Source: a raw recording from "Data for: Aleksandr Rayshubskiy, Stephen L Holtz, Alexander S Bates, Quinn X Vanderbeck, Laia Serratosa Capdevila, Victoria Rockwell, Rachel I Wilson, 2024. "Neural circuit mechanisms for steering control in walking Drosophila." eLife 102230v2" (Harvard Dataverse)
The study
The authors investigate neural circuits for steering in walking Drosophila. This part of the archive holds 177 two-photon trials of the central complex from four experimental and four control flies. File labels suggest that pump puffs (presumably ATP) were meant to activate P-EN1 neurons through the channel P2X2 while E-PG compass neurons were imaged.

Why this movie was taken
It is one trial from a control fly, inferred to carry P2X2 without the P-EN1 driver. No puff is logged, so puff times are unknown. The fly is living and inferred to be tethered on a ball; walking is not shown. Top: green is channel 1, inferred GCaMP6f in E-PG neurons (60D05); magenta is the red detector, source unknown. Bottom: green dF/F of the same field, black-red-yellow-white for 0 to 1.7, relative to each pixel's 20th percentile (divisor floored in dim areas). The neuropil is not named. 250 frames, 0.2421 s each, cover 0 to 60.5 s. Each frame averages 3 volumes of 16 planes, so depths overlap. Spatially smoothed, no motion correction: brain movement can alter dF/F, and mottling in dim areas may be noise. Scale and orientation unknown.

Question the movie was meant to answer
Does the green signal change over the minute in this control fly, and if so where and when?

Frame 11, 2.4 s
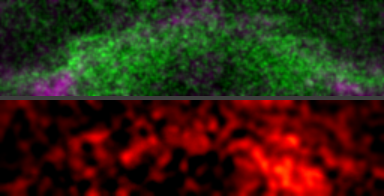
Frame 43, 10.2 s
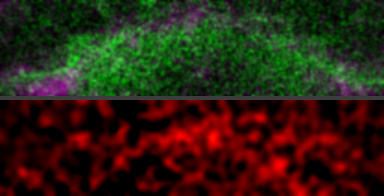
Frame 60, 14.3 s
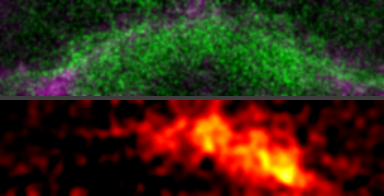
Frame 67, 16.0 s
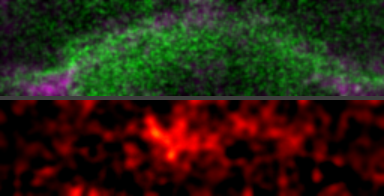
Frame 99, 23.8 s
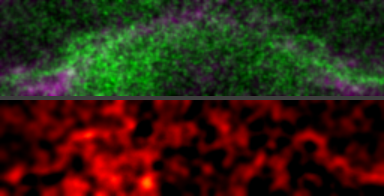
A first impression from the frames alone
Two putative E-PG axon bundles light up at different times, as if each reported a different set of wedges. Seen: the curved strip is bright at 1.7, 19.0, 51.8 and 55.2 s (weakly at 22.4 and 60.5 s), when ring activity sits at the cut edge or is nearly absent. The lateral strip is bright at 27.0, 34.5, 34.7, 44.2, 52.2, 53.5 and 56.9 s, when the bump fills the visible lower flank. The order curved then lateral occurs from 51.8 to 52.2 s and again from 55.2 to 56.9 s. Known: neighbouring E-PG wedges send axons to different bridge and gall targets. Inference: the strips are separate bundles from different wedges, with the curved one serving wedges at or below the field edge. Together they could recover the bump while it is out of view.

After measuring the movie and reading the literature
Strips beside fly compass follow different ring sectors
In five recordings of one fly, two thin strips beside the brain's ring-shaped compass brightened best with different parts of the ring, as expected if they hold fibres from different groups of compass cells, though the fibres themselves were not traced.

The fly's compass is a ring of E-PG neurons in which a patch, or bump, of activity marks heading. Two thin strips lie outside the near flank of the ring. The first reader saw them light at different moments and proposed that each carries axons from different ring wedges.

First, what could not be tested. Each frame averages 16 planes, so the strips were not traced to wedges or targets; walking is not shown; and the two-strip contrast comes from one control fly. That they are E-PG axons is inferred from the driver and known anatomy.

The observation holds. Both strips are distinct structures. In this movie 4 curved and 5 lateral peaks never coincide (9 of 9), and their correlation is 0.05. Separation is less clean elsewhere: in other trials the strips were active together at 6 of 17 curved peaks, and one trial had no curved peak. The curved-then-lateral order, seen twice here, is no rule: over 21 curved peaks the lateral one came later in 6, earlier in 6, together in 2 and not within 2 s in 7.

The useful test came from three trials with the field lower on the ring. If the curved strip serves wedges below the main movie's edge, it should match ring visible only there. It peaks at 208 degrees in 3 of 3 (r 0.45, 0.48, 0.72), the lateral strip at 160 (r 0.88-0.90). Resampling keeps the two apart in 5 of 5 trials. In the main movie alone, the curved strip's match is borderline (p 0.06).

Beyond the original report, the near lateral bundle splits into strands preferring about 100 and 155 degrees in 4 of 5 trials; trial 04 fails. A far-side split is clear in 2 of 5.

Averaging over depth and movement could blur tuning, and small leaks exist, but sham strips stay near zero and tuning survives regression. Averaging is an unlikely source, because strips and ring sectors share no pixels and the curved strip is anticorrelated with the nearest upper ring.

Two ideas are weaker. The known odd-even alternation in the gall is not what is seen. And finding the hidden bump from the strips adds only 0.02-0.04 to cross-validated R2. A second fly has a lateral strip that follows its near lobe (r 0.51) but no curved one at the seeds tried.

The paper passages found do not mention the strips. The nearest opened work gives wedge-specific routing in anatomy. What remains new is modest: sector-specific activity of strands beside the ring, in one fly, after a short search.

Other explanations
1. Brain movement or focus change: for, no axial correction, and motion plus red reach 22% of variance in trial 09; against, tuning survives regression, sham strips and red are weak, strips brighten separately. About 4%.
2. Projection, averaging or scattered light: each frame averages 16 planes and 3 volumes, so out-of-focus ring or two depths can overlap a strip. This could blur or mix tuning, and makes continuity with a wedge untestable. It is unlikely to create it: ring sectors and strip masks do not share pixels, the curved strip is anticorrelated with the nearest upper ring (about -0.48), its best sector lies well away, and sham strips are nearly flat. About 5%.
3. One bundle with a delayed signal: against, lags are 6 later, 6 earlier, 2 equal, 7 absent. About 3%.
4. The curved strip is ring-edge arbor, or neurites of another labelled cell type with similar tuning: not excluded without planes. About 15-20%; overlaps with the main account because wedge tuning would still be real.

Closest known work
Nearest opened: PMC9477501 (Hulse 2021, gall passages). EM shows E-PG axons from odd and even wedges in dorsal versus ventral gall, each compartment getting four sectors 90 degrees apart, citing Wolff 2015. Same: wedge-specific routing outside the ring. Differs: terminals and anatomy, alternating not contiguous, no activity. Left as new: activity of separate strands beside the ring, with different preferred sectors, in one fly.
PMC5440168 (Turner-Evans 2017, opened, passages): R60D05 E-PGs, bump imaging, and E-PG calcium imaging in the gall during P-EN activation; its legend says gall arbors show no stereotyped pattern. No sector tuning of separate bundles in the passages read.
PMC6278638 (Omoto 2018, opened, passages): R60D05 anatomy only.
PMC6283239 (opened, passages): cell catalogue, no activity.
PMC10881393 (opened): no match for gall.
Leads from memory, not opened: Seelig and Jayaraman 2015; the separate tracts of the columnar lineages.

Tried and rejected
A fixed curved-to-lateral order: rejected (cross-correlation peaks at -9, +2, -3, 0, +3 frames). Movement, red bleed-through and haze as the main cause: rejected, with small residual leaks noted. The far-side curved strip as mirror reporter of the far flank: r at most 0.25, inconsistent, undecided. Yellow/green haloes in the filtered tuning map: side lobes, discounted; the cyan lower strand was retested on unfiltered traces and held in 4 of 5 trials. The first registration script failed on an argument. Two last literature searches were refused, allowance used.

